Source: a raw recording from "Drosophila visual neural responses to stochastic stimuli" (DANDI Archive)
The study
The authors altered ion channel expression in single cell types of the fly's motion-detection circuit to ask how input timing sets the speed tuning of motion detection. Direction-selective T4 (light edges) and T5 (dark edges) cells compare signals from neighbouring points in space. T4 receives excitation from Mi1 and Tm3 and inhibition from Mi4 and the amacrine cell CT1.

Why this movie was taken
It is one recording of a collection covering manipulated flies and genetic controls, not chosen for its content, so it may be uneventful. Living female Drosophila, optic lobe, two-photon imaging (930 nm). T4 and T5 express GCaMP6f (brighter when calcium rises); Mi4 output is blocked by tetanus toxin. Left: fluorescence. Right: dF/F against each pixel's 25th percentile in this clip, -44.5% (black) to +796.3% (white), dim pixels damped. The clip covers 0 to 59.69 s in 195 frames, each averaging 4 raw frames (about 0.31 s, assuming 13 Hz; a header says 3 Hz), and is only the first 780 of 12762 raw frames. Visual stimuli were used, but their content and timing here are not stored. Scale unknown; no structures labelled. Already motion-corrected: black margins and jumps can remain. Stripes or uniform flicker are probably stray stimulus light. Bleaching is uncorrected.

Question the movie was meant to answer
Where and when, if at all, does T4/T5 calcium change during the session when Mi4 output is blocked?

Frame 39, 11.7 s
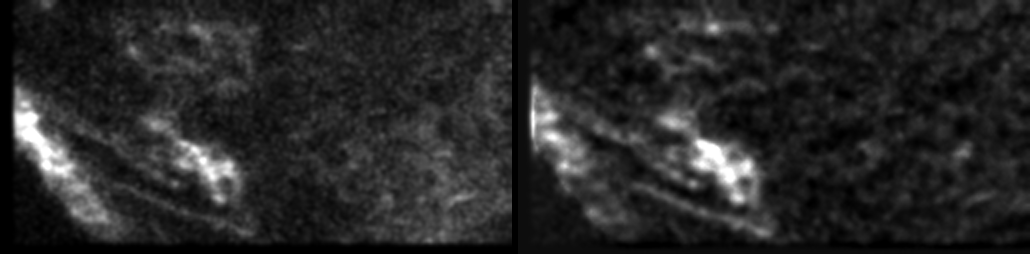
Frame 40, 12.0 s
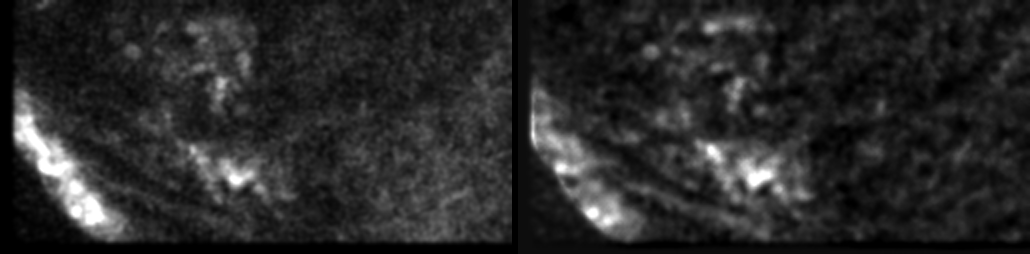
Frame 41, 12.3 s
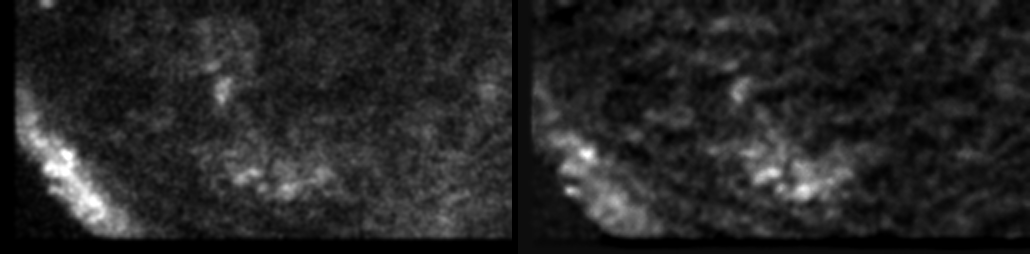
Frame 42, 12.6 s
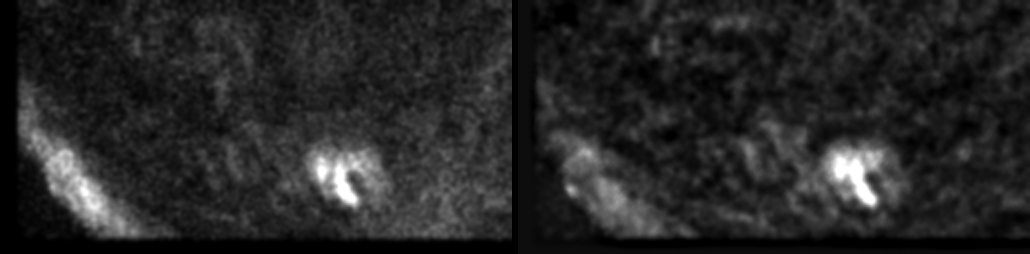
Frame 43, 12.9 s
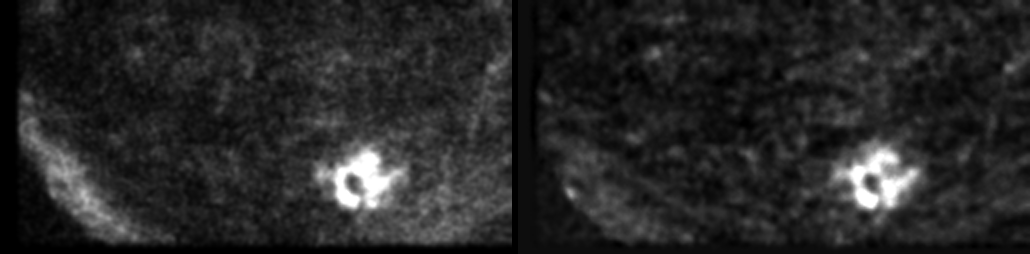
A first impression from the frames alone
The diagonal band carries its own travelling wave, which reverses with the stimulus. Frames: at 11.7 s the end of the band nearest the compact edge structure is brightest, and by 12.0 to 12.6 s the strongest part lies toward the opposite end. In the reverse pass the order flips: that opposite end lights first at 35.1 s, the middle is brightest at 35.4 to 35.7 s, and the first end is strongest at 36.3 s. The same strip of tissue therefore serves both directions, whereas deeper in the neuropil the two directions use neighbouring strips. Established: in medulla layer 10, T4 dendrites of all four direction subtypes share each column, and their terminals separate into layers only in the lobula plate. Inference: the band is a retinotopic sheet of mixed T4 dendrites, so one plane may show both dendrites and sorted terminals. This is stronger support for the dendrite reading than brightness alone, because a cell body layer need not be ordered by visual position.

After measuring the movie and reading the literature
A strip of fly motion cells maps visual position
In a living fly, a strip of tissue at the edge of the motion-detecting region lights up in sequence along its length, and the sequence runs backwards when activity crosses the rest of the tissue the other way, as expected if the strip is an orderly map of visual space.

What could not be tested comes first. There is no stimulus log, scale, anatomy or informative control, and no independent fly repeats the band result. The polarity test came out weaker than it first looked.

T4 and T5 cells gather input on dendrites where the direction subtypes share each point of visual space, and their axons separate by direction in the lobula plate. A dendrite sheet should respond to both directions in the same place and in spatial order.

The band does this. In 2 of 2 strong passes its activity is ordered along its length and reverses: upper left to lower right near 12 s (lag 1.7 frames, about 0.5 s), the other way near 36 s (2.4 frames, about 0.75 s). The two weak passes agree, pass 4 only loosely. The order survives shift correction, jitter and removal of clipped pixels, which matter because about two thirds of band pixels clip at some time. Averaging four raw frames limits time resolution to about 0.31 s, so lags are only a few samples, but it cannot make the order reverse. Taking the first minute leaves only two strong passes, one per direction. The reader's observation is confirmed.

The same band pixels serve both directions while interior pixels separate. Band and interior follow a roughly common position code in passes 1 to 3, but not in pass 4.

The band also responds weakly to passes 2 and 4: 0 of 9 band blocks prefer them. If the pairs are edges of opposite contrast, that suggests one cell class. But in the interior at matched visual position only 0 of 26 and 2 of 39 blocks prefer the weak passes, so much of the contrast may be a weaker response there. The band still falls further (median index 0.57 and 0.80 against 0.40 and 0.46). This is a hint, not a demonstration, and it lowers the evidence against cell bodies.

So retinotopy of the band is shown in this tissue; that it is dendrites is inferred (0.75); that it is T4 in medulla layer 10 rather than T5 in lobula layer 1 is undecided. The reader's interpretation is partly supported.

The only movie repeating the band has a different subject id but the same field (r = 0.857), so it is probably the same fly. Field-wide waves reverse in 2 of 5 other movies, including one separate fly; the other three do not clearly. No effect of Mi4 block can be claimed.

The source paper could not be opened. The nearest opened work images T4 dendrites of solitary cells. What remains is a real but expected example.

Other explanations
1. T5 dendrites in lobula layer 1 instead of T4 in M10 (about 0.30, inside the 0.75). Predicts the same data; polarity and anatomy unknown.
2. Cell bodies in the lobula plate cortex (about 0.13). For: ring-like textures; T4 somata, like T5 somata, lie there; somata could be roughly ordered by position. Against: 0 of 9 band blocks prefer the weak passes where mixed somata should include some, but the matched interior shows only 0 of 26 and 2 of 39, so this is now weak evidence.
3. Fibre tract or mixed neurites (about 0.08). For: active fibres run alongside. Against: the band is broad and granular.
4. Motion, registration, clipping or excerpting (under 0.02). Against: order holds after correction, jitter and removal of clipped pixels; frame averaging cannot reverse order.
5. Intrinsic activity not tied to a stimulus (about 0.02). Against: a separate fly reverses in the same windows. Limit: 1 separate fly; other movies unclear.
6. Effect of Mi4 block: not testable, no informative control.

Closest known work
Nearest opened: PMC13096777 (passages read): two-photon calcium imaging of T4c dendrites in the medulla, and dense overlap of the four subtypes' dendrites. Same candidate compartment; differs in solitary cells, subtype-restricted driver and gratings. Left as new: timing along a continuous candidate dendrite sheet and its reversal, in one tissue.
- PMC6797552 (passages read): T4 dendrites in M10, cell bodies in the lobula plate cortex, uncrossed medulla to lobula plate connections; EM, no activity.
- PMC7069908 (review, passages read): four T4 and T5 subtypes per column, T4 ON, T5 OFF, lobula plate layers one direction each. Predicts the result; no wave seen in the passages read.
- PMC5582866 (passages read): four preferred directions, one per lobula plate layer.
- PMC5047565 (passages read): T4/T5 terminals with GCaMP5, sublayers by direction; gratings.
- PMC13211874 (passages read): GCaMP6f in T4/T5 terminals, by layer.
- PMC4664581: tried, not available; not relied on.

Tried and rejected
- Displacement as the source of the lag: rejected.
- Clipping as the source of the order: rejected on unclipped pixels.
- My first contrast of band (0.7%) with whole interior (15% and 12% of pixels) as strong evidence for one polarity: narrowed. At matched position the interior figures fall to 6% and 9% of pixels, 0 of 26 and 2 of 39 blocks.
- My first matched interior positions (150-190 and 250) were bin starts; replaced by interpolated values.
- rec_15982294 as an independent replicate: rejected, same field.
- rec_15983234 as a control for the band: signals too small, shifts too large.
- M10 versus Lo1 from fibre geometry: not possible from one plane.
- Naming the polarity of the strong passes: no stimulus log.

